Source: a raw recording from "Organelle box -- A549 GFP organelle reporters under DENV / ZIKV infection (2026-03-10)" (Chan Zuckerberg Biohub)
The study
Live A549 human lung adenocarcinoma cells, each well carrying one GFP-tagged organelle marker (NPM1, H2BC21, ACTB, SLC3A2 or G3BP1), were imaged in 3D on a spinning-disk confocal, either uninfected (two wells) or infected with Dengue or Zika virus. The collection allows organelle reporters and label-free phase to be compared across these conditions.

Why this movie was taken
It is one uninfected control field (well A4) among 31 control, 16 Dengue and 16 Zika fields with this marker. It was not chosen for what it shows and may be uneventful. Left: GFP-tagged SLC3A2, a plasma membrane marker, as a maximum projection that may not span the whole cell depth (gamma 0.7, fixed contrast; the brightest parts can saturate). Right: label-free phase, one plane. Only 4 frames, at 0, 6, 12 and 18 h after the first frame; 0.353 µm per pixel. Filming began a few hours after virus was added to the infected wells; no virus was added here. Cells can move, divide or detach unseen between frames. Bleaching, drift and focus are not corrected.

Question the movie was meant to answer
In uninfected cells, what do the SLC3A2 signal, cell shape and cell number do over 18 h, if anything, as a baseline for the infected wells?

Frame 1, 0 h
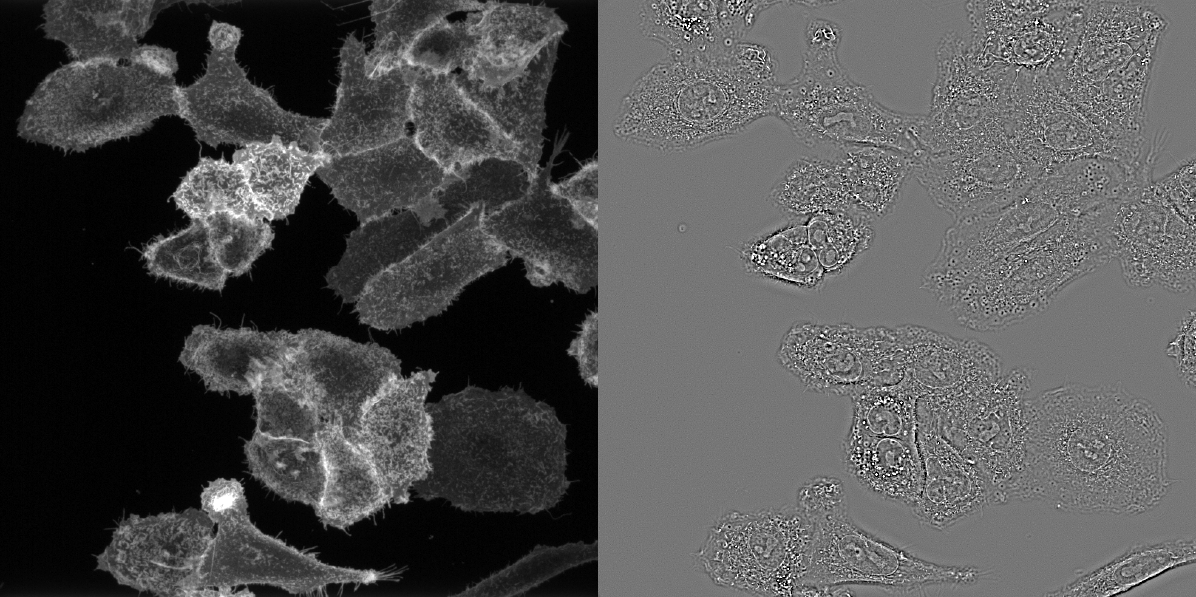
These A549 lung carcinoma cells display SLC3A2 (CD98hc, also called 4F2hc) over their surface. In other work, this single-pass glycoprotein carries amino acid transporters such as LAT1 and xCT to the plasma membrane and associates with β-integrins, linking nutrient uptake to adhesion and growth. GFP-SLC3A2 therefore outlines the cell and its membrane folds. With no virus added, this field tests how growth, movement and culture time alone alter that surface, the baseline for the Dengue and Zika wells.

The population looks healthy and subconfluent: about thirty cells form loose islands over roughly half the substrate, with bare space to spread into, and phase shows intact nuclei with nucleoli. SLC3A2 marks cell-cell contacts, fine hair-like protrusions at free edges (filopodia or retraction fibres), and short ridges on the upper surface that are probably microvilli. Two compact neighbours carry a dense, bright mat of these ridges, whereas a broadly spread cell beside the lower island is dim. Folded membrane packs more marker into each projected pixel, but expression could differ too. The compact pair may be recent daughters, though their division was not seen. The dark interiors of the two thicker cells below them may mean that the projection misses their tops. No cell is clearly in mitosis.

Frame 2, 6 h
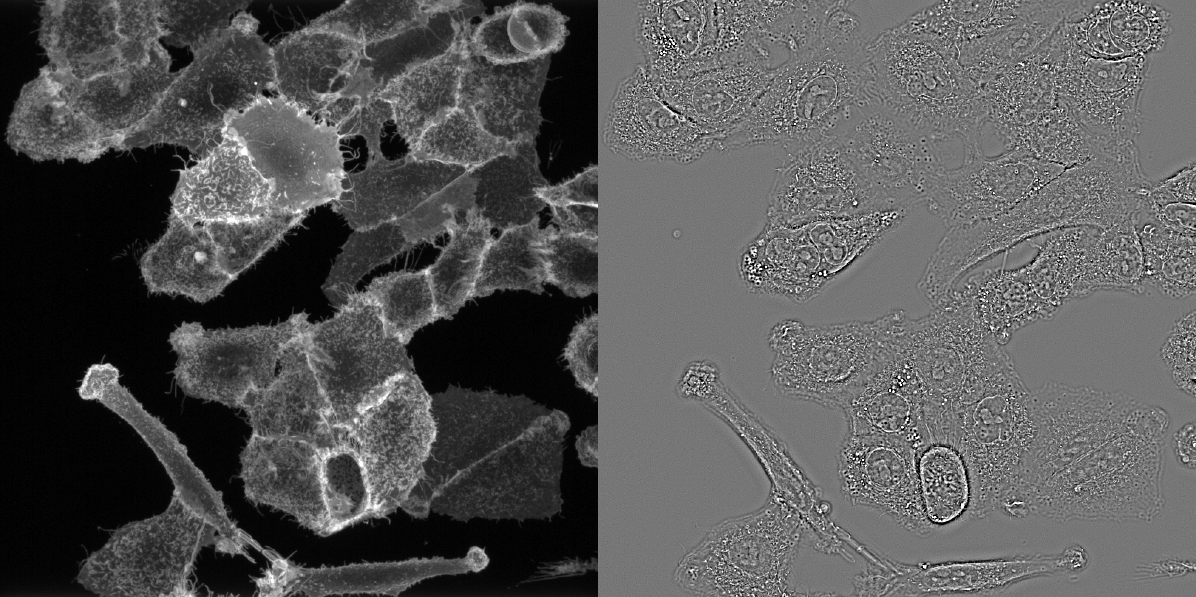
The uninfected cells are still proliferating, migrating and remodelling their surface. The broad, dim cell beside the lower island has become two similarly dim cells sharing a straight contact within much the same footprint, most likely an unseen division followed by respreading. In that island, a wedge-shaped cell has given way to a rounded, sharply refractile one with no visible nuclear outline, probably in mitosis; its dark centre in the SLC3A2 projection suggests its top was missed. Migration has also bridged the two islands, and two long spindle cells now sit below, origin unresolved.

At the free edge of the upper island, two nuclei now share one compact, ridged SLC3A2 outline: one nucleus is bent into a crescent around its round partner, and a smooth disc of membrane lies between them. A crescent host nucleus is typical of one cell engulfed by another (entosis, PMC10907354), but two cells pressed tightly over each other, perhaps recent daughters, would look similar.

In the bright pair, one neighbour keeps its ridges while the other has probably flattened into a smooth sheet edged with fibres, roughly doubling its area to about 1,000 µm². It may have lost microvilli by loosening their ezrin-actin links and used the stored membrane to spread, though stress cannot be excluded. Its ridge-free surface remains about three times brighter than the dim pair, so folding alone cannot explain the earlier contrast: SLC3A2 level probably differs between cells too.

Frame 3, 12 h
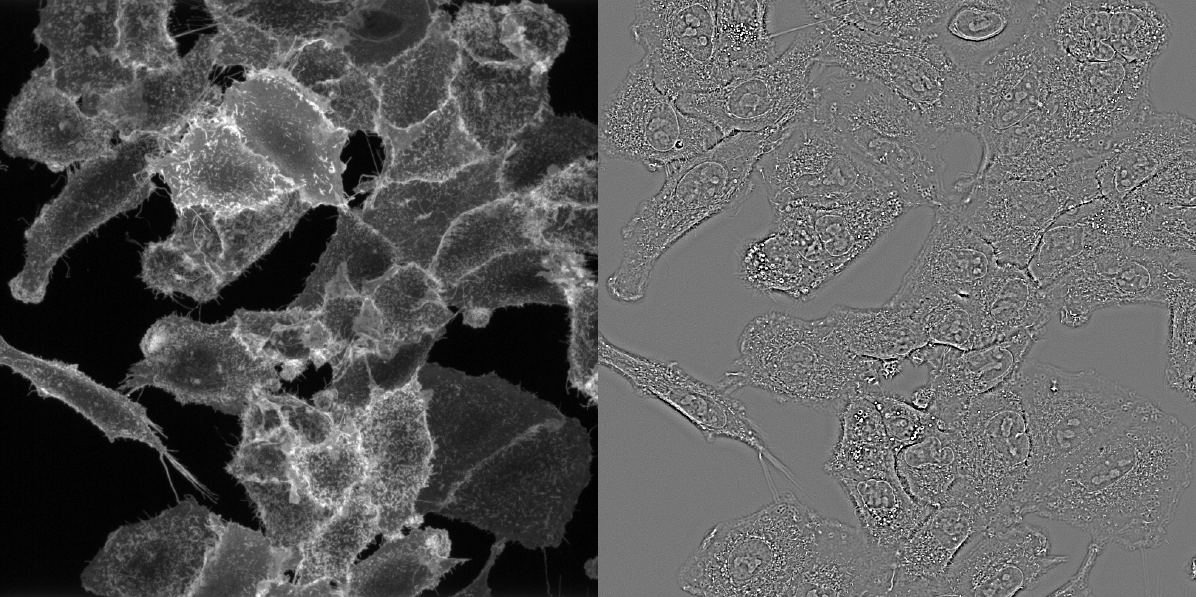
The uninfected population is still growing and closing its gaps. Where the lower island held a rounded cell, flat, ridge-covered cells now lie, consistent with a completed division. Beside them, the space of two granule-rich cells now holds about four small, close-packed SLC3A2 outlines, several with granules, which suggests that these cells divided too. Neighbours have also shifted, and individual daughters cannot be assigned.

A refractile oval at the upper edge of the field is probably not mitotic: at about 21 by 12 µm it is smaller than the rounded cell of 6 h, and it shows a smooth inner outline like a nuclear envelope around a nucleolus-like body. It sits within a thin, dim, organelle-poor sheet, so it is more likely the thick nuclear region of a cell that is contracting or being squeezed. Migration continues: a spindle cell at the left edge carries long fibres at one end, probably retraction fibres left as its rear detached, and an elongated cell now reaches into the gap beside the upper island.

The smooth bright cell stays spread and has regained scattered short ridges, while its neighbour's dense mat has thinned. Microvilli thus appear to be turning over as membrane and cortical actin reorganise, and lasting stress becomes less likely. Both cells stay bright, and the dim pair stays dim while spreading further, which supports stable cell-to-cell differences in SLC3A2 level.

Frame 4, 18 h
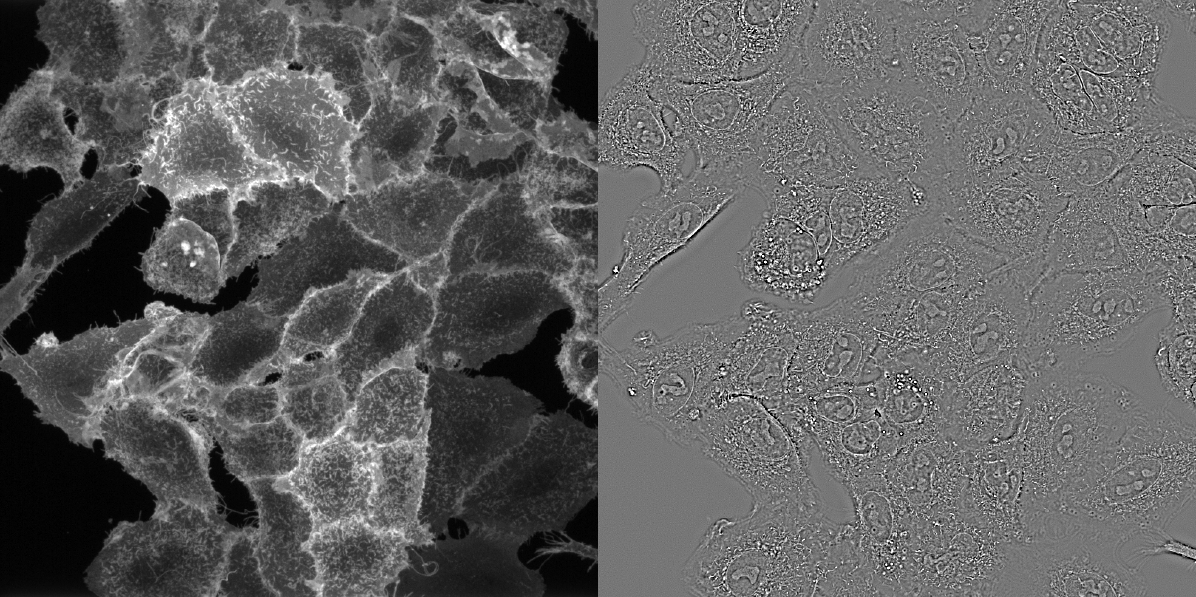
The uninfected cells have closed most of the gap between the islands and are settling into a near-continuous sheet, now over about 85% of the field. Spreading and migration fill the space, helped by proliferation: about 45 cells are present against about 30 at the start, although some may have entered from outside. Flat cells whose nuclei show nucleoli now occupy the upper edge where the refractile oval lay, so that compact shape was temporary. In the lower island, SLC3A2 now outlines straighter, more regular contacts than at 12 h, probably as junctions and cortical tension mature.

Where the crescent-shaped nucleus lay at 6 h, two intact nuclei sit side by side beneath a thick, bright SLC3A2 seam. No degrading inner cell is evident, which favours overlapping neighbours or a reversible cell-in-cell state, if these are the same cells.

Both bright neighbours now carry scattered, longer ridges, further evidence that microvilli turn over, while the dim pair remains dim.

Below the bright pair, a compact, granule-rich cell has gained several large SLC3A2 spots. A single one there at 6 h was gone by 12 h, so such spots come and go. They may be internalised marker in endolysosomes or folded surface membrane, which the projection cannot separate; its granules were present from the start. This shows that isolated bright spots can occur without virus, while most cells keep SLC3A2 at their surface.

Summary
SLC3A2 carries amino acid transporters to the plasma membrane and binds β-integrins, so its GFP signal outlines contacts, protrusions and surface folds. At 0 h, about thirty uninfected A549 cells formed loose islands. By 6 h, migration had joined the islands, and a broad dim cell had been replaced by two dim cells in much the same footprint, most likely after an unseen division. A rounded, refractile cell in the lower island at 6 h was probably mitotic, and flat cells later occupied its place; a smaller refractile oval at the upper edge at 12 h kept a nuclear outline and was probably not. At 6 h two nuclei in the upper island, one bent into a crescent around the other, shared a compact outline. One of two bright neighbours replaced its short surface ridges with a smooth, spread surface by 6 h, regained scattered ridges by 12 h and carried more at 18 h. By 18 h, spreading, migration and proliferation had made a near-continuous sheet with gaps remaining. SLC3A2 stayed mainly at cell surfaces and contacts.

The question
The movie answers partly. SLC3A2 remains a surface and contact marker in all four frames, with large differences between cells and no field-wide loss: the median signal over cell-covered area rises by about 20%, and two other control fields, one in the same well and one in another, show no loss either. This small rise cannot be read as biology because bleaching, focus and projection depth are uncontrolled. Shape changes are clear: cells spread, elongate, round up and pack together, with straighter contacts in the lower island at 18 h than at 12 h. Cell cover rises from about 54% to 86% of the field and cell number from about 30 to about 45, but cells crossing the field edges and unseen divisions prevent a growth rate. Rounding, smooth surfaces, crescent-shaped nuclei and bright spots therefore occur without added virus. One field cannot show how common they are.

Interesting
1. SLC3A2 level may persist through division. The dim cell at 0 h is followed by a dim pair through 18 h, at under half the field's median signal throughout, while the bright neighbours stay above it. Confidence is moderate for persistence, lower for inheritance. Track lineages at 10-minute intervals and compare GFP with total SLC3A2 antibody staining, since only reporter level may differ.

2. Surface ridges, probably microvilli, may store membrane used for spreading. One bright neighbour is smooth at 6 h with roughly twice its earlier area, then ridged again at 12 and 18 h without shrinking back. Reorganisation is clear; the mechanism is a guess, and regrowth while spread means that new membrane may also be added. Image ezrin and actin at high speed in 3D, and perturb ezrin phosphorylation.

3. The compact, granule-rich cell below the bright pair shows one bright SLC3A2 spot at 6 h, none at 12 h and several at 18 h, so the spots are not a steady build-up. Granules appear there from 0 h, before these spots. This could be endolysosomal marker or folded membrane; confidence is low, and continuous identity is only likely. Test with z-stacks, LAMP1 staining and surface-only antibody labelling.

4. The crescent-shaped nucleus at 6 h resembles entosis, in which an outer cell's nucleus bends around an engulfed cell (PMC10907354), but two intact nuclei lie there side by side at 18 h. Overlapping neighbours or daughters are at least as likely; confidence is low. Full-depth z-stacks at short intervals would decide.

